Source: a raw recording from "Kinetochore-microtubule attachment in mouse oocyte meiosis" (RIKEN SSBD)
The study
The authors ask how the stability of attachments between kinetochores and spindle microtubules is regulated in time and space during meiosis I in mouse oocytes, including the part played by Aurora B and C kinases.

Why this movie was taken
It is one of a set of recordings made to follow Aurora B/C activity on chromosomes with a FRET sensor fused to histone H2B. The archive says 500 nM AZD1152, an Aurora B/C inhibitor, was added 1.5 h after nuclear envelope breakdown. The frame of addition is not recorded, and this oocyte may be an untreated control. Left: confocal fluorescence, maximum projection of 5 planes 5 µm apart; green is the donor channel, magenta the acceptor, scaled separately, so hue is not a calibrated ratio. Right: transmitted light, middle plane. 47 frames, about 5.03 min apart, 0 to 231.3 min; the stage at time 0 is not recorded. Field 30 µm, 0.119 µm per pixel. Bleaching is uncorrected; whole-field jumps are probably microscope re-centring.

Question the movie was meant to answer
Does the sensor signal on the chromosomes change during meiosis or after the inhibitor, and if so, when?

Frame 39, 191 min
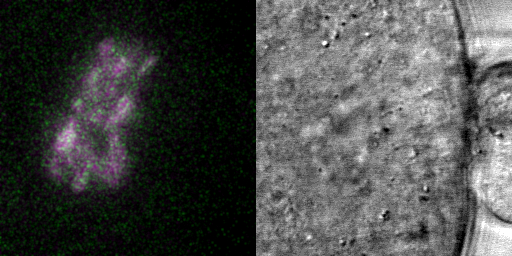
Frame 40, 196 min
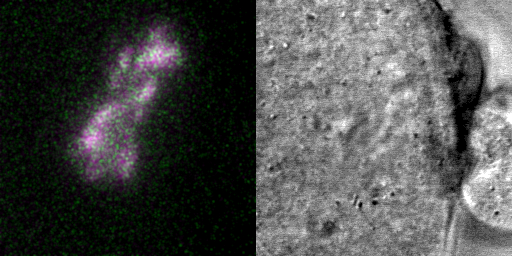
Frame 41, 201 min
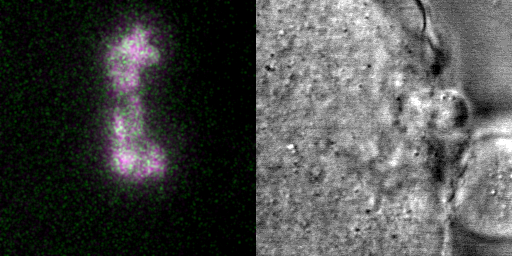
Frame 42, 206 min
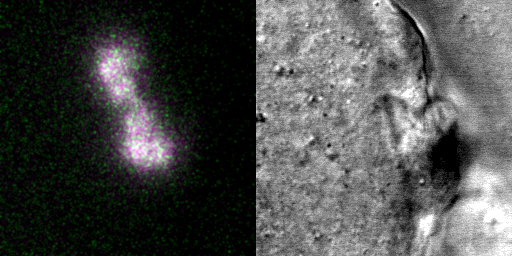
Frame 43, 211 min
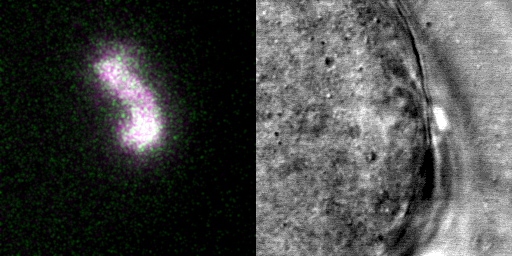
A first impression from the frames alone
A chromosome-free outpocketing appears, the cortex folds into a cleft, then the border becomes smooth again within about 20 min. Seen: the border is smooth through 181-186 min. At 191 min a rounded, granule-containing body about 19 µm across lies against a flattened border. A second, darker bulge stands beside it at 196 min, a small refractile bulge at 201 min and an inward fold at 206 min. By 211 min all are gone. No H2B signal enters any of them. Established: mouse oocytes with both Aurora B and C impaired can start and then retract polar bodies (PMC3937256). Inference: there seem to be several protrusion sites followed by an inward fold, which looks more like unstable cortical contraction or blebbing than one orderly furrow. A failed midzone or RhoA zone under Aurora B/C inhibition could cause this. An unrelated neighbouring cell or debris drifting past is the main alternative for the rounded body, but it would not easily explain the cleft.

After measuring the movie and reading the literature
An egg bulges but fails to divide
As its chromosomes stretch apart, a mouse egg cell flattens at the surface, shows two or more bulges with no clear chromosomes in them and an inward fold, and about 25 to 30 minutes later looks smooth again with its visible chromosomes still in one joined mass inside.

What could not be tested comes first. Whether the large body is continuous with this oocyte, and whether the drug caused the event, need the full transmitted-light stack and labelled treated and control oocytes. Neither is in these files.

A mouse oocyte ends meiosis I by pushing half its chromosomes into a small polar body. Oocyte L22 appears to try and fail. Its surface is smooth to 181 min (residual at most 0.16 µm), distorts at 186 min and flattens at 191-196 min, while the chromosome mass stretches from aspect ratio 1.3 to 3.0. A rounded body 19 µm tall lies at the flattened border; a darker bulge, a small bulge and an inward fold follow. The first reader saw these correctly but ended them too early: folds remain at 211 min, and the surface looks smooth from 216 min. That recovery is by eye. The measured residual stays at 0.33-0.34 µm in the last two frames.

The large body has no chromosome signal in 3 of 3 frames, by a measure that finds about a third of the signal in the L23 protrusion. The body slides down and blurs at 206 min, so it may have left the field. Several outlines in one plane need not be several sites: L23's single protrusion also breaks into loops as it collapses.

Of four oocytes, three reached anaphase-like stretching and all three disturbed the cortex; two ended with a near-smooth border and one joined mass, and L26 was undecided. Only L23 shows an attached protrusion collapsing in view. None of the other movies has a chromosome-free body, though H2B overlap there comes from a projection. L7 did not reach anaphase and its cortex is out of view.

Failed polar-body cytokinesis is the best explanation for L22 (about 80%); resorption of its large body is less sure (about 65%). Integrated H2B does not fall, but that measure jumps by a quarter in L26, so it excludes only large losses. Aurora B/C inhibition is a likely cause (about 65%), inferred and untested; the display ratio shows no clear step.

This is known biology. Oocytes with Aurora B and C disrupted start polar bodies and retract them, which the authors liken to AZD1152 (PMC3937256); protrusion with failed furrowing is also stated in PMC6168559, and a bulge beside a one-sided furrow occurs in normal meiosis II (PMC3179692). The source could be read only as an abstract. What is left as new is fine detail in one oocyte.

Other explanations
Large L22 body persists out of field or focus while the small bulges and fold resolve nearby: about 25% (compatible with failed cytokinesis, or with a chromosome-free polar body). For: downward motion and blur at frame 42. Against: by analogy only, L23 collapses in view.
Unrelated cell, debris or old polar body drifting past: about 10% for the large body. For: sharply rounded, slides along the border, continuity not shown, and no other movie has a chromosome-free body. Against: appears at the start of anaphase with cortical flattening, and does not explain the other bulge and the fold.
Several independent unstable cortical sites (blebbing): about 20%. For: two or three outlines in successive frames. Against: one plane through a single collapsing protrusion gives several loops, as in L23 frames 40-42.
Phototoxicity or oocyte ageing instead of the drug: about 10-15%. For: about 3.9 h imaging and no labelled untreated control reaching anaphase. Against: onset tied to anaphase in 3 of 3 oocytes.

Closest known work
Nearest: PMC3937256 (opened). Mouse oocytes with both Aurora B and C disrupted (AURKC-DN) begin to extrude polar bodies, fail cytokinesis and retract them (about 95% failure); the authors compare this to ZM447439 and AZD1152. Same: start, failure, retraction. Differs: mutant protein, 20 min frames; the passages I read say nothing of a chromosome-free bulge or several folds, and I did not see its movie S4.
PMC4534787 (review, opened): meiosis I cytokinesis failure after kinase-dead Aurora-C, partly recapitulated by high-dose AZD1152 or ZM447439. No cortical detail in the passages read.
PMC6168559 (opened): protrusion accompanies anaphase; states that Aurora B/C-disrupted oocytes protrude but furrowing fails.
PMC3179692 (opened): normal meiosis II has a cap protrusion and a one-sided midzone furrow before the spindle rotates. Resembles bulge beside fold; differs in stage and in success.
PMC2995614 and PMC2912357: ids tried, not in the collection, not read.
Left as new: only the 5 min detail in one oocyte of an apparently empty bulge beside chromosomes nearly parallel to the cortex.

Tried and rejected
Border tracing: good for frames 28-38; cuts across bulges at 39-43, hops between lines at 44-45 and stays above baseline at 46-47, so it supports onset and flattening but not full recovery. First intensity script crashed, rerun as a check. L7 as a smooth-border control: rejected, cortex not in view. Display ratio: about 1.2 before and 1.12-1.15 at frames 42-47 in L22; channels separately scaled, nonlinear display, so neither treatment nor kinase activity follows. Integrated H2B as proof of no loss: rejected as weak, see L26 jump. Chromosome misalignment as evidence of treatment: dropped, since it was never measured and ring shapes may be a plate seen end-on.
Projection and excerpting: transmitted light is one plane, so one folded protrusion can look like several bulges, and an attached body can look separate. Fluorescence is a maximum projection of 5 planes over about 20 µm: it should reveal chromosomes in a body within that depth, so emptiness is fairly safe, but H2B 'inside' the L23 and L26 protrusions is lateral overlap and could lie above or below. The 30 µm chromosome-centred field can remove a body from view. No repeated frames at those listed: differences 24-43 grey levels.

